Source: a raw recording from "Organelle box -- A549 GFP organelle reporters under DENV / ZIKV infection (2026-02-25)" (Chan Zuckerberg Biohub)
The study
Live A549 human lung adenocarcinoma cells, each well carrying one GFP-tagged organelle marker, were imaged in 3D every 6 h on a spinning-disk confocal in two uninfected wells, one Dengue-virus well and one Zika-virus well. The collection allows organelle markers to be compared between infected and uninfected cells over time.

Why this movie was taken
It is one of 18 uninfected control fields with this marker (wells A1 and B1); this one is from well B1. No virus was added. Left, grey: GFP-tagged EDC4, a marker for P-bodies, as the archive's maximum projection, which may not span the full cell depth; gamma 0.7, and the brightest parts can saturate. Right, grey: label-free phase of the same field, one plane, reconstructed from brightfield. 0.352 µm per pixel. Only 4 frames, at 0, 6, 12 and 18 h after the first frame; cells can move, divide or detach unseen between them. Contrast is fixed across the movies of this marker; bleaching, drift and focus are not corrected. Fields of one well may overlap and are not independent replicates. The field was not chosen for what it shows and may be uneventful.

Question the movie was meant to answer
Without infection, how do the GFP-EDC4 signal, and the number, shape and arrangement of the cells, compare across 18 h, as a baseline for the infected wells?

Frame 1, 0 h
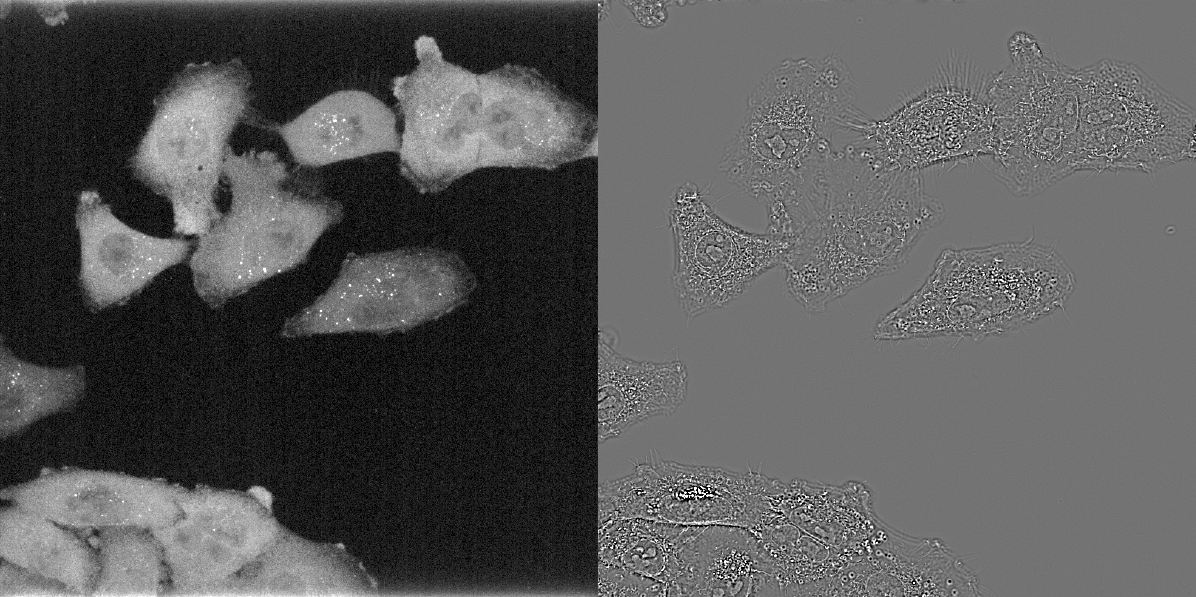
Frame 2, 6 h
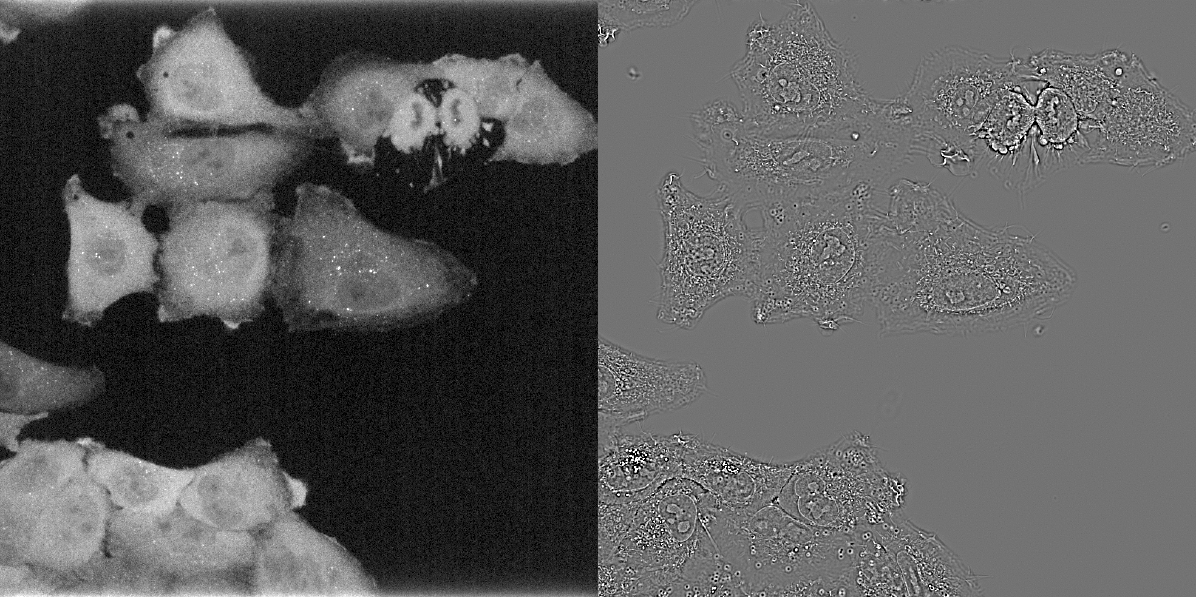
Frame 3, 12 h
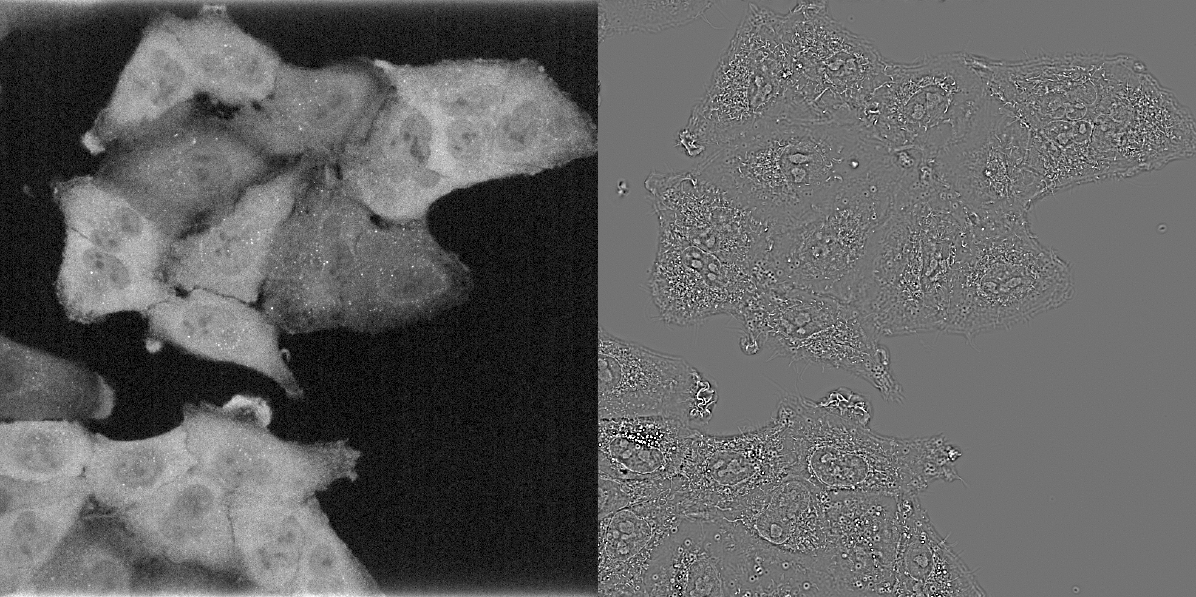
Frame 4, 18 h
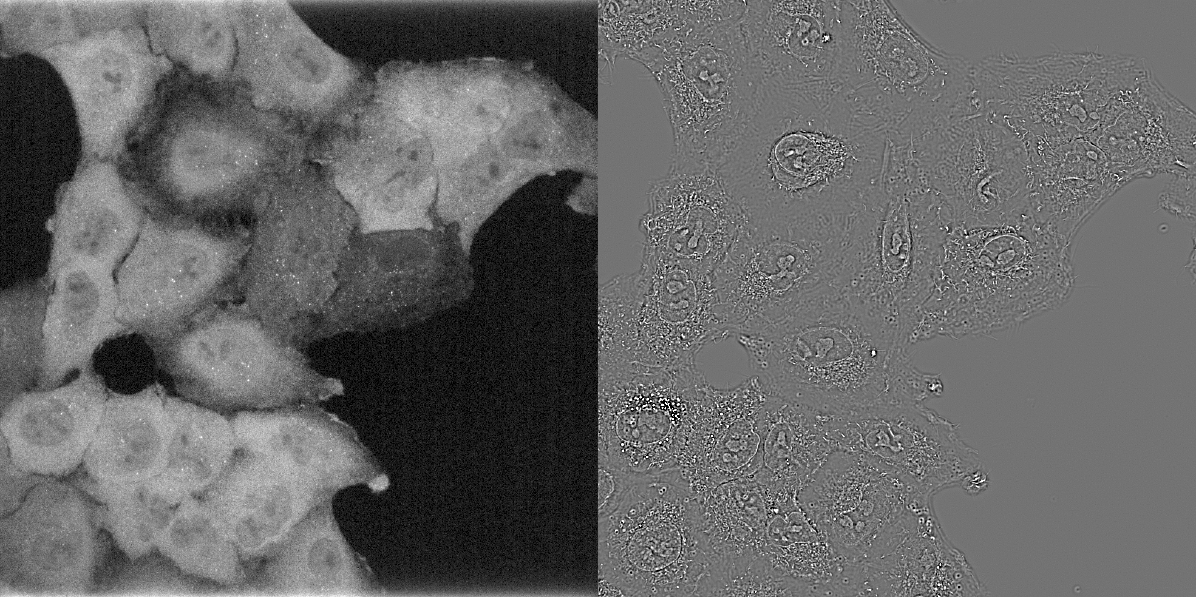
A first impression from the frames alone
P-bodies shift from a few bright clusters to many fine scattered specks. At 6 h the triangle holds about twenty bright puncta near its nucleus. At 12 h about as many can be found around two nuclei, but they are finer and scattered, and at 18 h the dim cells show a fine speckle. This resembles a change in size distribution more than simple disappearance. Inference: after probable mitotic dissolution, P-bodies may nucleate afresh in large numbers and have not yet coarsened. A threshold count of bright puncta would then overstate loss. Bleaching, focus or flattening could also make puncta look finer.

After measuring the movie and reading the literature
P-body dots dim even in undivided cells
The brightest P-body dots in one patch of uninfected cells become rarer between 6 and 12 hours, but four nearby-well cells that kept a single nucleus also lose bright dots, so this movie cannot show that cell division scattered them into many small new ones.

P-bodies are RNA-protein droplets that dissolve when a cell divides and reform in its daughters. The first reader saw bright puncta in a triangular cell at 6 h give way to finer, scattered specks in two cells at 12 and 18 h, and proposed that division had reset P-bodies to many small ones.

The tests that would settle this cannot be run here: the division is not filmed, there are no z-stacks, and there is no bleaching control. What can be measured is one supposed mother and one supposed pair of daughters. At a fixed threshold they hold 32 puncta, then 34, then 27. From 6 to 12 h those above twice that threshold fall from 11 to 4, while those above a slightly lower one rise from 40 to 47. The shape of the distribution does change. However, summed signal falls by 22%, scatter is inconsistent, and size is below resolution, so 'finer' means 'dimmer'.

Is division needed? Four cells in two fields of another well, each with one continuous nucleus in both channels, were followed by hand. All four have fewer bright puncta at 12 h than at 6 h. Loss of bright puncta over 18 h also appears in four of six movies; one is uninformative, and one Zika field rises. So bright puncta can be lost without division.

This is not a refutation of the reader. The four cells were chosen by eye, two first gained bright puncta, one has no net dimming over 18 h, and only two change significantly in amplitude. In three of four the 6 to 12 h fall is smaller than in the target pair. Most important, shrinking every punctum uniformly predicts the 12 h counts of the undivided cells within five, yet predicts 17 in the pair where 34 are found. That excess is what fresh nucleation would give. It is also what noise would give: two of the later nuclei carry peaks at about the density of the surrounding cell. No growth of puncta follows from 12 to 18 h, as coarsening would require.

The display could have produced part of the change. A maximum projection of spreading cells, reduced in size and possibly not spanning the cell, makes puncta look dimmer and its noise skewed. Bleaching alone fits poorly but is not excluded.

Nothing is reported in the record. Mitotic dissolution with fewer P-bodies in daughters is published (PMC3534667), as are changes over hours without division (PMC6828937). The reader's warning stands: half-strength puncta are recovered only about a third of the time, so threshold counts confuse dimming with loss.

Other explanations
1. Mitotic dissolution then many small, not-yet-coarsened P-bodies (the reader), about 15%. For: twice as many detections at 12 h as uniform dimming predicts, unlike 4 of 4 undivided cells; pair's max-projection EDC4 stays near the triangle's (401, 446, 400), as after division. Against: division not seen; only a small rise in dim peaks; no coarsening from 12 to 18 h (mean 110 and 110); noise peaks over later nuclei; n = 1.

2. Bleaching as sole cause, about 10%. For: tissue median intensity falls 451 to 382 in the main movie. Against: pair total signal kept from 6 to 12 h; Zika field 2 rises at 12 h; in the best-followed cell puncta above 150 go 12 to 1 while cytoplasm falls 30% (a threshold exaggerates this; mean amplitude falls 33%, similar to cytoplasm, so dilution or bleaching is possible in that cell).

3. Focus, flattening or limited z coverage, about 10% as sole cause. Phase texture drops from 0 to 6 h (SD 40 to 26) but is flat from 6 to 18 h. GFP depth cannot be checked; spreading changes what a maximum projection shows.

4. Different cells, about 5%. The two differ in intensity (232 v 183 at 12 h; 225 v 118 at 18 h), so one may not be a daughter.

5. Noise specks: contribute to the faint class; share unknown.

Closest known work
PMC3534667 (Aizer et al. 2013; passages opened), the nearest. Same: P-bodies, including Hedls/EDC4 staining, dissolve in mitosis and reform soon after; daughters hold fewer than the mother; no memory of mother's number. Differs: U2OS, GFP-Dcp1a, 6-min imaging; the passages read do not describe many small puncta that coarsen. What would be left as new is only that many-and-small phase, which is not established here.

PMC6828937 (Malcolm et al. 2019; passages opened). Same: number, marker intensity and area of GE-1/HEDLS (EDC4) P-bodies change over hours without cell-cycle progress. Differs: fixed, serum-starved, dexamethasone-synchronised Neuro 2A cells.

PMC13615683 (DYRK1B, 2026; passages opened): kinase activity sets P-body abundance; no comparable time course in the passages read.

PMC9987799 (not opened; abstract): EDC4 interactions.

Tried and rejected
- Field counts with an intensity-scaled threshold: undercount bright cells; in uninfected2_3 they even rise at 6 h. Replaced by fixed thresholds.
- Dim-cytoplasm densities: the sampled area grows and its cell mix changes, so whole-tissue counts were added.
- Stack width as size, and summed flux as condensed fraction (0.027 at 6 h; 0.016 and 0.027 at 12 h; 0.013 and 0.026 at 18 h): degenerate or noisy. One daughter keeps the mother's fraction, which does not support a general loss of condensation.
- Inverted-image control alone: too lenient.
- Injection of the 6 h puncta recovered 73-79% at full and 33-37% at half strength, so counts understate dimmed puncta.
- My first draft said division was refuted as the cause; the dimming comparison in a check does not allow that.
- Literature: a check gave nothing relevant; a check was refused (no searches left).

